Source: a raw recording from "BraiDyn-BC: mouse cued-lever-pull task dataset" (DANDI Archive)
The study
Wide-field calcium imaging of mouse neocortex with behavioural measurements over 15 sessions, in which 25 water-restricted, head-fixed mice learned to pull a lever with the right forelimb within 1 s of a tone and hold it for water. The collection was made to relate cortex-wide activity to movement and learning.

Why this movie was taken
It is one routine excerpt, not chosen for its content: training day 10, awake female VG1-GC#73 (VGluT1-Cre::Ai162, 126 days old). GCaMP6s in excitatory neurons reports population calcium, not single cells, through intact skull. Olfactory bulbs are at top, visual cortex at bottom, left hemisphere on the left. Left panel: blue-excited fluorescence, fixed contrast. Right panel: blue minus violet dF/F against each pixel's 25th percentile in this clip, -4.0% (black) to +36.8% (white); some blood-flow signal remains on vessels. There are 199 frames over 0-59.4 s, each averaging 9 raw frames (about 0.3 s), so faster events blur. Spatial scale not recorded. Tones (0.2 s) without a timely pull: 3.8, 8.3, 13.0, 17.4, 21.6, 26.6, 31.1, 36.0, 40.2, 45.0 s; with a successful pull: 50.7 s, water 51.2 s. Lever pulled 46.2-46.4, 47.0, 51.1-54.6, 56.7-57.9 s; licks 51.5-53.8, 57.2-57.8 s. Body movement was logged in 2 s means.

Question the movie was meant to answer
Where and when does cortical activity change, and how does it relate to tones, pulls, licking, water and body movement?

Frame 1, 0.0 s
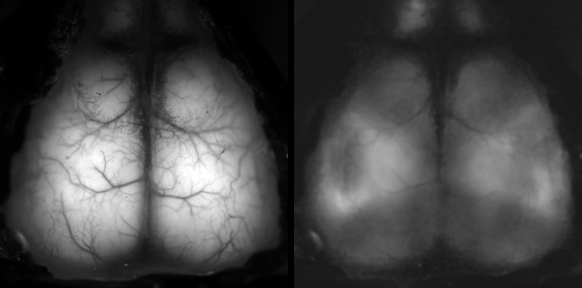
The dorsal neocortex of an awake, head-fixed mouse is being read through intact skull: excitatory (VGluT1) neurons carry GCaMP6s, so each patch reports the pooled calcium of many cells and their processes, mostly in upper layers. Behind the olfactory bulbs lie the frontal motor areas, then limb, trunk and whisker somatosensory cortex, and visual cortex at the back, with the superior sagittal sinus between the hemispheres. Thalamic input and long-range cortical connections, including callosal ones, link these areas. A right-forelimb pull should engage left forelimb motor and sensory cortex, while licking and whole-body movement usually recruit wider, bilateral networks. The clip tests how these patterns follow tones, mostly missed, and a late rewarded pull.

No tone or pull has been logged yet, but the cortex is already active: GCaMP dF/F is raised on both sides in central somatosensory territory, probably limb and trunk, and along posterolateral bands near the whisker area, while frontal and visual cortex stay lower. The olfactory bulbs are also raised, perhaps from sniffing. This somatosensory emphasis suggests spontaneous body or whisker movement, or internally generated activity; one frame cannot separate them. Dark vessels mark residual blood absorption, and GCaMP6s decays slowly, so some signal may predate the clip.

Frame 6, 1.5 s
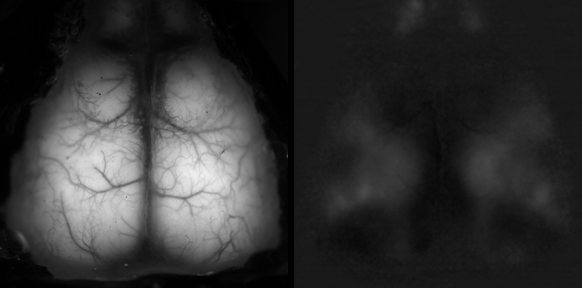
The somatosensory event strengthens briefly, then the whole dorsal cortex quiets before any tone or pull. Limb and trunk signal climbs on both sides to about 26% at 0.6 s, the right catching up with the left, so new firing was still adding calcium after the clip began and the opening signal was not purely leftover decay. Frontal, visual and midline retrosplenial cortex are dimming by 0.9 s. Central somatosensory and posterolateral whisker-related patches outlast them but are faint by 1.5 s, when parts of posterior and midline cortex fall below their 25th-percentile reference.

A loss this large within about a second suggests that excitatory firing dropped sharply across areas, with GCaMP6s unbinding and calcium clearance setting much of the pace; delayed blood-volume changes could deepen the dips. The near-symmetrical fall points to shared drive being withdrawn, probably as a body movement or arousal bout ended: the load sensor averaged 1.4 times the session mean over the first 2 s, though that mean cannot time the movement within this second. The olfactory bulbs fade too but stay slightly raised.

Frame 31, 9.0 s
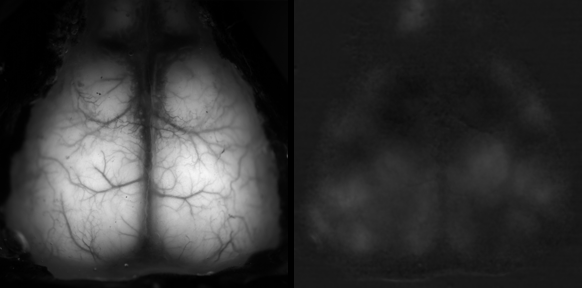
The cortex passes through short, mostly bilateral activations, two of which peak just after missed tones. Limb, frontal and lateral cortex rises at 2.1-2.4 s, before any tone, and frontal and lateral areas are below reference by 3.3 s. Anterolateral frontal cortex is already rising at 3.6 s; after the first tone at 3.8 s, limb, forelimb and anterolateral frontal populations climb together to about 8-11% at 4.2 s and are quiet again by 4.8 s. Sound-triggered arousal or movement could add to this, but cannot have started all of it.

Retrosplenial cortex peaks at 6.0 s, then frontal motor and right lateral somatosensory cortex at 6.6-6.9 s, before most areas go quiet at 7.5-7.8 s. With no pull logged and little body movement, this looks internally driven or linked to whisking.

The strongest event meets the second tone. Medial frontal cortex jumps from about 3% to 13-14% by 8.4 s, within 0.4 s of the sound, with lateral somatosensory and retrosplenial cortex at 10-12%; limb cortex peaks one frame later. Sounds evoke small, uninstructed body movements in other mice (PMC9905016), so a triggered arousal or movement response is plausible, although frontal signal had begun to lift at 8.1 s. By 9.0 s only faint somatosensory and posterolateral patches and the left olfactory bulb remain, and the frontal recruitment never became a pull.

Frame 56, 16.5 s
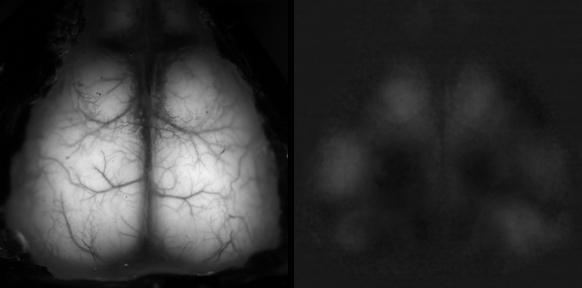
Excitatory activity shifts from posterior to frontal and lateral cortex, with a brief post-tone rise and a lull between. Left visual cortex leads from 9.3 s, and midline retrosplenial and right lateral somatosensory cortex join by 10.2 s. Most areas are below reference at 10.8 s; retrosplenial and visual cortex then rise again on both sides at 12.0-12.3 s and fade by 12.9 s. The posterolateral patches probably include lateral visual cortex.

After the third tone at 13.0 s, limb, forelimb and lateral populations lift together from about -2% to 3-4% at 13.2-13.5 s. By 14.1 s most of the cortex is below reference, and limb cortex reaches the display floor at 14.4 s. A small sound-triggered body adjustment fits this timing, but the miss shows no strong motor recruitment.

At 14.7-15.0 s frontal motor and lateral, probably whisker, somatosensory areas rise on both sides while limb and trunk cortex stays low. Whisker motor and sensory cortex are known to be reciprocally connected, so whisking is plausible but untested; logged body movement is only about 0.2 of the session average. The pattern fades by 15.9 s and returns at 16.5 s, now favouring the left laterally, so it comes in brief repeats. With no pull logged and the next tone still ahead, it looks internally driven or linked to unrecorded movement.

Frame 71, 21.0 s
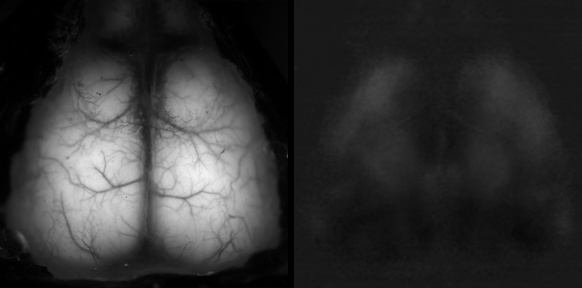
Excitatory populations alternate between two opposed bilateral patterns, with no strong, sustained response to the fourth tone. The frontal and lateral activity has collapsed by 17.4 s, as that tone sounds, leaving the left olfactory bulb raised. At 18.0 s limb and trunk somatosensory cortex rises weakly while posterior cortex is low. A sound-triggered body adjustment is possible, but the rise is no larger than the spontaneous changes seen before.

By 19.5 s, about 2 s after the missed tone, the earlier frontal-lateral pattern returns more strongly, now with retrosplenial and visual cortex, while limb and trunk cortex sinks well below reference. Its return suggests a recurring network state, perhaps linked to whisking or arousal; withdrawn excitatory drive or local inhibition could explain the limb dip. The late timing argues against a direct auditory response.

The contrast dissolves by 20.4 s. At 21.0 s weak anterolateral and limb activity remains while posterior cortex is low, with no pull logged.

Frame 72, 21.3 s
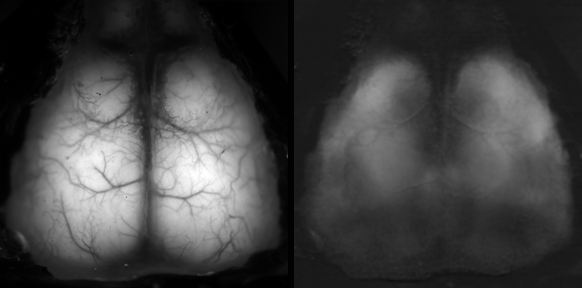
Excitatory populations across much of the dorsal cortex activate together within about 0.3 s, the fastest broad rise so far. Calcium climbs most in anterolateral frontal cortex and the adjoining lateral somatosensory cortex, probably face or mouth territory, with the strongest patch on the right. Limb and trunk cortex rises too, while a medial frontal patch on each side and the cortex beside the midline lag. Posterior cortex recovers from its low to only slightly above reference.

The weak 21.0 s pattern had the same layout, so this looks like growth of activity already under way. The fifth tone is logged at 21.6 s, so a sound response is an unlikely cause, though this averaged frame may reach tone onset. A spontaneous facial and body movement or arousal bout is more likely; anticipation is possible but untested. Fine vessel edges also stand out, so slight brain motion may contribute locally. Limb and frontal-lateral areas, opposed at 19.5 s, now rise together, so that opposition is not fixed.

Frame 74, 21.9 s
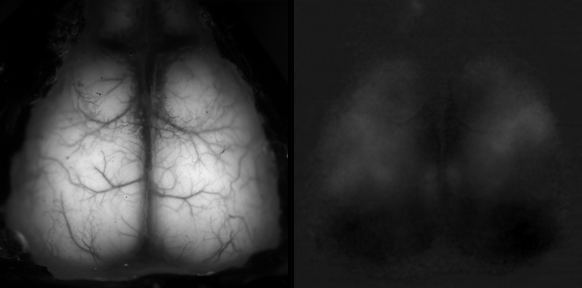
The widespread activation falls away as the fifth tone sounds, and excitatory activity retreats to somatosensory cortex. By 21.6 s anterolateral frontal signal has dropped from about 18% to 7% and the medial frontal patches sit near reference, while limb and trunk cortex holds up better, especially on the left. By 21.9 s this too has faded, leaving weak lateral somatosensory activity and small patches beside the midline. Visual cortex sinks below reference on both sides, deepest on the right, and uncorrected fluorescence dips with it, as reduced firing would predict.

The loss is steep but not unusual here: the frontal event at 8.4 s also lost more than half its signal within one frame. Uncorrected fluorescence rose and fell with the corrected signal, and the image moved by only about a tenth of a pixel, so a short, synchronous burst of firing explains the event better than brain motion or imperfect violet correction. It probably accompanied a brief movement or arousal bout. Here limb activation leads the tone instead of following it, and this miss brings no new motor recruitment within about 0.6 s.

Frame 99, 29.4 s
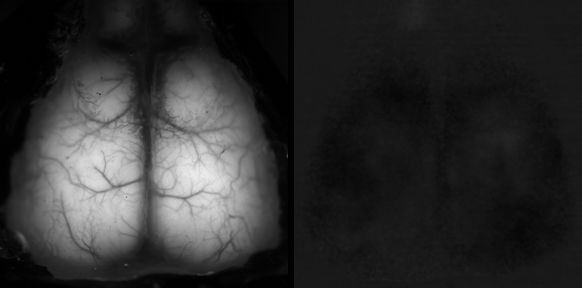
Excitatory populations return strongly to the frontal-lateral pattern after the fifth missed tone, then activate broadly twice around the sixth. At 23.1 s frontal motor cortex reaches 11-13%, with lateral somatosensory, retrosplenial and lateral visual areas raised on both sides while limb and trunk cortex stays at reference. By 24.3 s this has gone, leaving weak left limb signal and low posterior cortex. Medial frontal and retrosplenial cortex rise again at 24.9 s, and most areas are quiet by 25.8 s.

Right visual cortex stirs at 26.1 s, and medial frontal, lateral somatosensory and retrosplenial cortex are near their peak in the 26.4 s frame, most of which precedes the tone at 26.6 s. Frontal signal has halved by 27.0 s, just as limb cortex joins. The tone therefore did not start the frontal part, although the later limb rise could be a sound-triggered body adjustment; the lateral signal may include auditory cortex.

A second wave begins in frontal-lateral and lateral visual cortex at 28.2 s, spreads to limb and retrosplenial cortex at 28.5-28.8 s, and falls below reference by 29.4 s. Because these patterns recur both before and after tones, with logged body movement only 0.2-0.3 of the session average, changing internal state or unrecorded whisking fits better than one fixed tone response.

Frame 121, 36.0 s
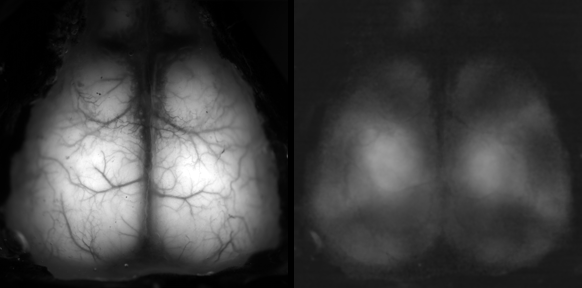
Excitatory populations pass from frontal-lateral to limb cortex, empty as the seventh tone sounds, rebound briefly in limb cortex, and later build the strongest limb and trunk activation since the opening. Medial frontal and lateral somatosensory cortex lead at 30.0 s; by 30.6 s probable whisker and limb cortex are active while right visual cortex stays low. At 31.2 s, just after the tone at 31.1 s, nearly everything is at or below reference. Limb and forelimb cortex then jumps to about 4-7% at 31.5 s, more on the left, with a left posterolateral spot. This rise starts from the lull, so a small sound-triggered body adjustment is plausible.

By 32.7 s most of the cortex is below reference, with only weak anterolateral frontal signal. Medial frontal and retrosplenial cortex follow at 33.6 s, then anterolateral frontal and lateral visual cortex at 34.8 s. These frontal events, 2.5 and 3.7 s after the tone, do not look like a fixed response to it.

Limb signal is growing by 35.4 s, reaches 12% at 35.7 s, and by 36.0 s limb and trunk cortex dominates on both sides, more on the left, with raw GCaMP fluorescence brightening too. The growth precedes the tone now beginning. With no pull logged, bilateral sensory feedback from a posture or limb movement is likely, though average body movement over 34-36 s is modest, 0.4 of the session mean.

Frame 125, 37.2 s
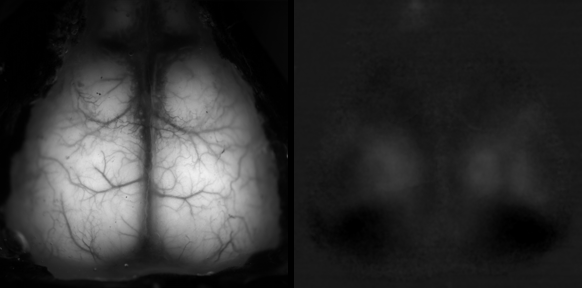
The limb and trunk activation peaks just after the eighth missed tone, then collapses, and visual cortex falls into a bilateral trough. By 36.3 s GCaMP signal has risen to 21-23% in limb and trunk cortex and spread to frontal, anterolateral (probably face or mouth) and posterolateral areas; forelimb cortex is stronger on the left. The tone may have added to this, but the rise had already begun. A relatively low lateral zone, probably whisker barrel cortex, lies between the active areas, which favours limb, trunk or facial movement over whisking. Logged body movement averages 0.6 of the session mean over 36-38 s, the highest since the opening seconds.

From 36.6 s the activity recedes unevenly: frontal cortex empties first, while limb cortex and a lateral patch on the right linger faintly at 37.2 s. This fade over several frames, with raw fluorescence dimming too, fits reduced firing and calcium clearance. Visual cortex also sank after the 21.3 s event, so suppression of visual firing after body-related activation is possible. Raw fluorescence in lateral visual cortex dips as far as the corrected signal, so vascular correction did not create this trough. No pull follows the tone.

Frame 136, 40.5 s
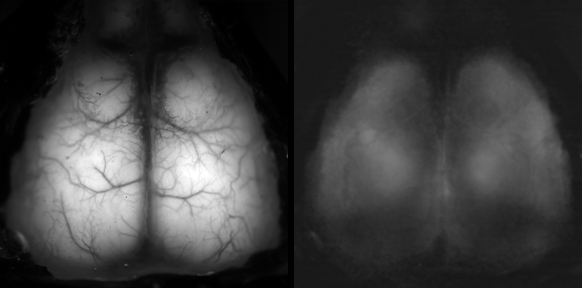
Excitatory populations swing twice between frontal-lateral and limb somatosensory cortex, then activate broadly after the ninth tone. At 37.5 s the trough that followed the limb event covers frontal as well as visual cortex, leaving only the limb cores at reference. At 37.8 s, 1.8 s after the missed tone at 36.0 s, frontal motor and anterolateral somatosensory cortex rises on both sides, most on the right, while limb, trunk and most posterior cortex is below reference. The varied delay of this pattern across trials argues against a fixed tone response.

It fades by 38.4 s. Compact limb patches then peak near 39.3 s, stronger on the left, with anterolateral cortex low; visual cortex, mainly the left, is raised at 39.0 s, so limb activation does not always accompany visual suppression. By 39.9 s frontal, lateral and retrosplenial areas take over.

At 40.5 s, 0.3 s after the tone, limb and forelimb cortex more than doubles to about 11-14%, and anterolateral frontal and lateral cortex rises with it. Sound-triggered arousal or body movement is plausible; raw fluorescence rises similarly and the image hardly moves, so brain motion does not explain it, although the sagittal sinus also brightens briefly. No pull is logged.

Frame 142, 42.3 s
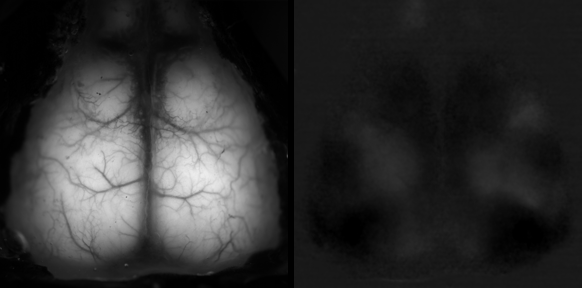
Excitatory populations sharpen the broad post-tone activation into a limb, trunk and probable face somatosensory pattern weighted to the left hemisphere, then fall into a visual trough. Limb and trunk cortex peaks near 41.1-41.4 s, about 1 s after the missed tone, at about 21% on the left and 15-16% on the right. Forelimb cortex is more one-sided, about 20% against 9-11%. Medial frontal cortex falls at the same time and probable barrel cortex stays relatively low, so body or limb movement fits better than whisking. Since left forelimb cortex serves the right limb, a right-limb movement too small to register on the lever is one possible explanation; no pull is logged, and body movement averages 0.6 of the session mean.

Frontal cortex fades first, whereas a right posterolateral strip is still bright at 41.7 s. By 42.0-42.3 s lateral visual cortex is at or near the display floor on both sides as limb signal wanes. This sequence repeats that of 36-37 s, strengthening the link between body-related activation and a later visual trough. Raw fluorescence falls with the corrected signal, so reduced firing, from inhibition or withdrawn drive, is the simpler reading, although a small vascular share cannot be excluded.

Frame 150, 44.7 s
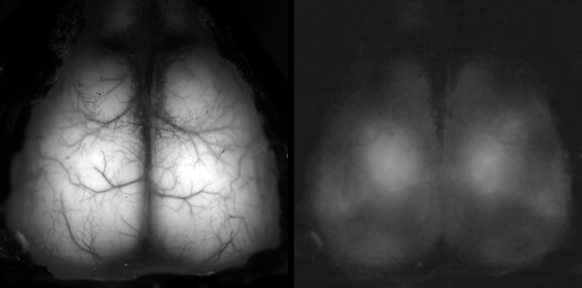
Visual cortex rebounds abruptly, then excitatory activity returns to limb and trunk cortex in two waves, the second much stronger. By 42.6 s the visual trough has gone and small visual patches on both sides rise above reference while limb signal nearly vanishes. Blood volume usually changes more slowly than this, so a brief drop in visual firing followed by renewed drive is the likelier account of the trough.

At 43.2 s limb, trunk and visual areas rise together, then fade by 43.8 s, with limb cortex outlasting most areas; anterolateral frontal cortex stays below reference. Medial frontal and limb cortex are raised at 44.4 s, and by 44.7 s limb and trunk cortex brightens steeply to 18-19% on both sides, in raw GCaMP fluorescence too. The image is stable to about a hundredth of a pixel here, so brain motion does not add to the rise. The tenth tone is still 0.3 s away and the next pull 1.5 s away. Logged body movement averages 1.8 times the session mean over 44-46 s, so a spontaneous posture or limb movement is likelier than a sound response; the symmetry does not suggest a specific right-forelimb command.

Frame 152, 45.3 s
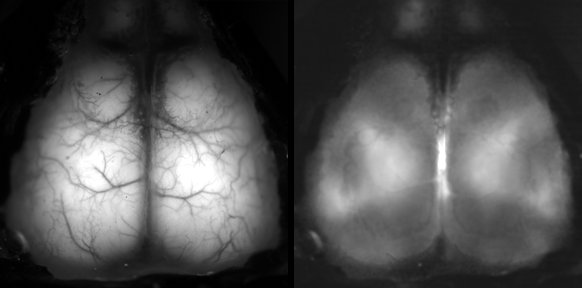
Excitatory populations in limb and trunk cortex keep activating, and the event spreads across both hemispheres as the tenth tone sounds. By 45.0 s the limb signal has reached about 25%, with lateral and posterolateral strips joining on each side. By 45.3 s the limb core is levelling off, while frontal motor cortex and the olfactory bulbs rise and the outer strips hold. Probable barrel and visual cortex stay relatively low, as in the earlier body-related events. With body movement at 1.8 times the session mean, a vigorous posture or facial movement that began before the tone is likely. The tone may add arousal or auditory drive, especially laterally.

The superior sagittal sinus suddenly becomes the brightest structure at 45.3 s, its raw fluorescence up by about half. It holds blood rather than neurons, and the image shifts by only a few hundredths of a pixel, so a venous blood change, perhaps from body straining, is likelier than sideways brain motion. It adds light along the midline, while the wider frontal rise has its own separate shape. No pull is logged until 46.2 s, too late for reward; the bilateral pattern could include preparation, but does not single out right-forelimb control.

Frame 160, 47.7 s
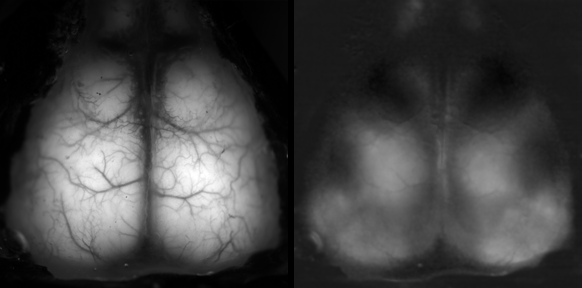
Left forelimb cortex outweighs the right as the mouse makes its late pull, matching a right-forelimb movement. The excess grows in the 45.9 s frame, just before lever detection: the left forelimb area reaches about 31% while the right stays at 17%. At 46.2 s, as the pull is logged, it is about 36% against 22%. The limb cores differ less, although the left is clipped at the display limit and its full lead is hidden. This is the largest left excess so far, but the event at 41 s showed a smaller one without a lever pull, so such a bias need not mean that the lever moved. Because firing rose before lever detection, motor command and sensory feedback probably mix here. The sinus signal halves by 45.6 s and keeps fading as the left excess grows, so that disturbance does not explain it.

The excess then shrinks as both sides fall, but the left stays about 1.5 times the right at 47.4 s, with no second left-sided surge after the 47.0 s pull. Visual cortex climbs late, to about 20% on both sides at 46.8-47.1 s, and is still near 15% at 47.7 s, when frontal cortex dips below reference and probable barrel cortex is low. A visual trough therefore does not have to follow body-related activation. No water or licking accompanies this late attempt.

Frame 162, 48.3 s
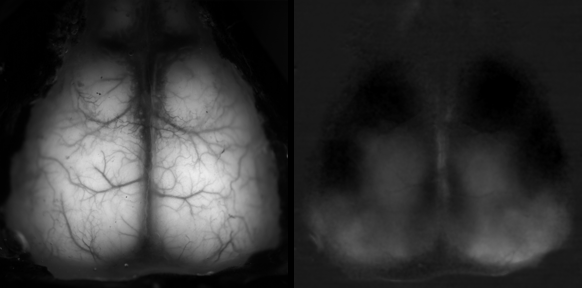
Excitatory activity withdraws from the limb areas after the late pulls, and visual cortex is the last to let go. Limb and trunk GCaMP signal drops almost equally on both sides from 47.7 to 48.3 s, a graded fade that fits the end of movement-related firing followed by calcium clearance. Visual cortex brightens again at 48.0 s, most on the posterior right, then dims by 48.3 s but remains the most active territory. Its different timing suggests a separate drive, perhaps arousal or visual input, rather than leftover limb activity.

Meanwhile the frontal trough reaches the display floor and widens, joining low lateral, probable barrel cortex on both sides by 48.3 s; retrosplenial cortex beside the midline sinks too. Frontal motor firing has probably dropped after the attempt. A delayed blood-volume increase is a weaker explanation: raw frontal fluorescence falls by only 2-3%, and subtracting the violet signal deepens the trough, the opposite of what extra absorption left uncorrected would do. The size of the drop is therefore uncertain even if its direction is not. No tone, pull or lick is logged here.

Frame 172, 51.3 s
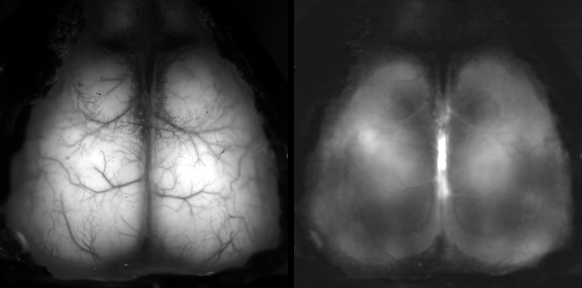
The cortex falls quiet after a bout of frontal and visual activity, then excitatory populations activate widely with the first successful pull. The frontal and barrel trough is deepest at 48.6 s, but by 48.9 s anterolateral frontal cortex has risen above reference, and compact lateral visual patches brighten to 15-18% on both sides. Recovery this fast suits renewed firing better than a blood-volume change. Frontal activity is more medial at 49.8 s, joined by lateral somatosensory cortex, perhaps during whisking, then fades by 50.4 s.

At the tone (50.7 s) only faint left limb and right visual signal remain. Earlier tones in similar lulls were missed, so quiet alone does not predict success. In the 51.0 s frame, which includes pull onset, left forelimb cortex already reaches about 15% against 8% on the right; by 51.3 s limb cortex is bright on both sides and the forelimb areas stand at 28% and 18%. This left focus fits motor command plus sensory feedback from the right limb. Sound, arousal, bracing, water delivery and imminent licking may broaden the response. The saturated sinus, with the image displaced by less than a tenth of a pixel, points to a venous blood change along the midline; it does not produce the left focus.

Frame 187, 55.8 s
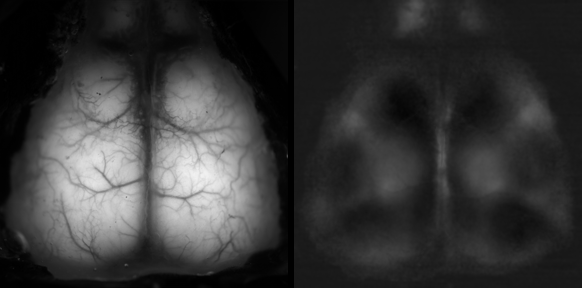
Excitatory populations shift from the left-biased pull response to sustained limb and trunk activation during holding and drinking, and the forelimb bias reverses. By 52.2 s the forelimb areas are equal; left forelimb cortex then falls to about 10% at 53.4-54.0 s while the right stays near 17%, and both limb cores remain bright. Holding the lever therefore lacks the pull's left excess, and bracing or left-forelimb movement may contribute. The sinus fades by 52.5 s while limb cortex stays bright, so vascular signal does not explain this. Body movement over 52-56 s is 1.7-1.9 times the session mean.

Anterolateral frontal cortex, near motor territory needed for licking in other mice (PMC6859494), is strongest at 51.6-51.9 s but weakens well before licking ends. At 54.3 s, after the last lick, limb signal climbs again, and around lever release at 54.6-54.9 s visual and retrosplenial cortex surge too, to 14-18%, with a second sinus flash. This suggests a whole-body adjustment or arousal at release, not tongue movement alone.

By 55.8 s limb activity has dropped steeply and medial frontal cortex is below reference, leaving weak, probable face patches; visual cortex has lost nearly all of its surge. The olfactory bulbs, rising since about 51.6 s, outlast the cortical fall, perhaps reflecting sniffing.

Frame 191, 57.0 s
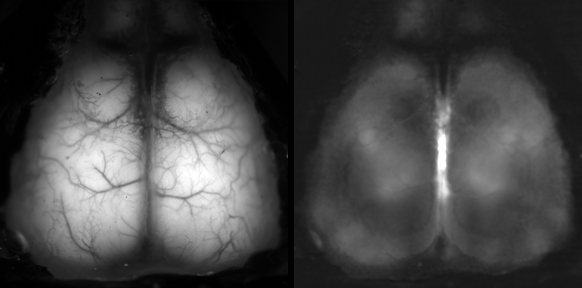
Excitatory populations empty almost completely, then activate across both hemispheres as the mouse starts an uncued pull. Limb and probable face signals fade through 56.1 s and are nearly gone by 56.4 s, when the medial frontal trough is deepest and probable barrel cortex is low. Raw frontal fluorescence stays near its usual low level then, so much of this particular trough depends on the violet subtraction. Visual cortex dips at 56.1 s and has already recovered by 56.4 s, so the two troughs probably reflect separate changes.

At 56.7 s, with pull onset, limb, trunk and left posterolateral cortex rise, and by 57.0 s the increase covers most of the cortex while medial frontal patches lag. Unlike the 46.2 s pull, this one brings no clear left forelimb excess, about 15% on each side; bracing, arousal and preparation for licking, logged from 57.2 s, may dominate. The sinus saturates again, as near 51.3 s, with raw fluorescence up by about 70% while the image moves less than a tenth of a pixel, so a movement-related venous change is likelier than brain shift. It brightens the midline most. The olfactory bulbs do not brighten with it, so the change is not uniform.

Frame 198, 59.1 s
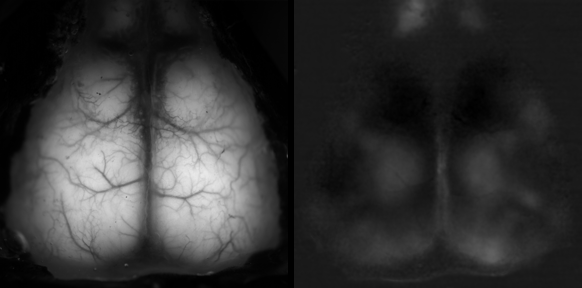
Excitatory populations carry the broad activation through the uncued pull and its unrewarded licks, then narrow to limb and trunk cortex around lever release before shutting down. Frontal and anterolateral, probably mouth, areas stay raised at 57.3-57.6 s, more on the right, consistent with licking to check for water. By 58.2 s the sinus signal has largely gone, yet both limb cores are at their brightest here, so that disturbance does not explain them. Licking and the pull have just ended, so release or posture feedback is likely, with slow GCaMP6s kinetics adding delay. No clear left forelimb excess emerges.

Limb signal then fades over about 0.9 s, fitting reduced firing and calcium clearance. By 59.1 s medial frontal cortex is in a deep bilateral trough and left probable barrel cortex is low, while a right posterior visual patch persists. This resembles the aftermath of the earlier late pulls, suggesting a recurring post-movement state, though blood volume may deepen the trough. The olfactory bulbs brighten late and outlast the cortex, perhaps with sniffing.

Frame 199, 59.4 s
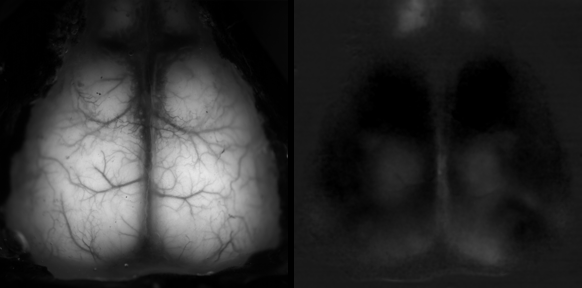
Excitatory activity keeps draining from the dorsal cortex 1.5 s after lever release, and the post-movement trough spreads beyond frontal cortex. The medial frontal areas reach the display floor on both sides, so their true depth is hidden, and probable barrel cortex is now low on the right as well as the left. Both limb cores continue their slow, even fade. The right posterior visual patch dims too, while lateral visual cortex beside it dips below reference, so the visual activity is not a sustained counterweight to the trough.

The layout resembles 48.3 s, after the other unrewarded pulls, but it also resembles 3.3 s, before any tone or pull, and frontal cortex sank at 37.5 s after a limb event without a pull. The trough therefore looks like a common sequel to limb and trunk activation, perhaps reduced frontal and whisker-area drive, rather than a signature of ending an attempt. Its bilateral form argues against a right-forelimb-specific effect. Raw frontal fluorescence falls by a similar amount, so the violet correction did not create this trough, although residual sinus signal shows that vascular correction is imperfect. The olfactory bulbs, especially the left, remain raised, so the loss is not a uniform dimming.

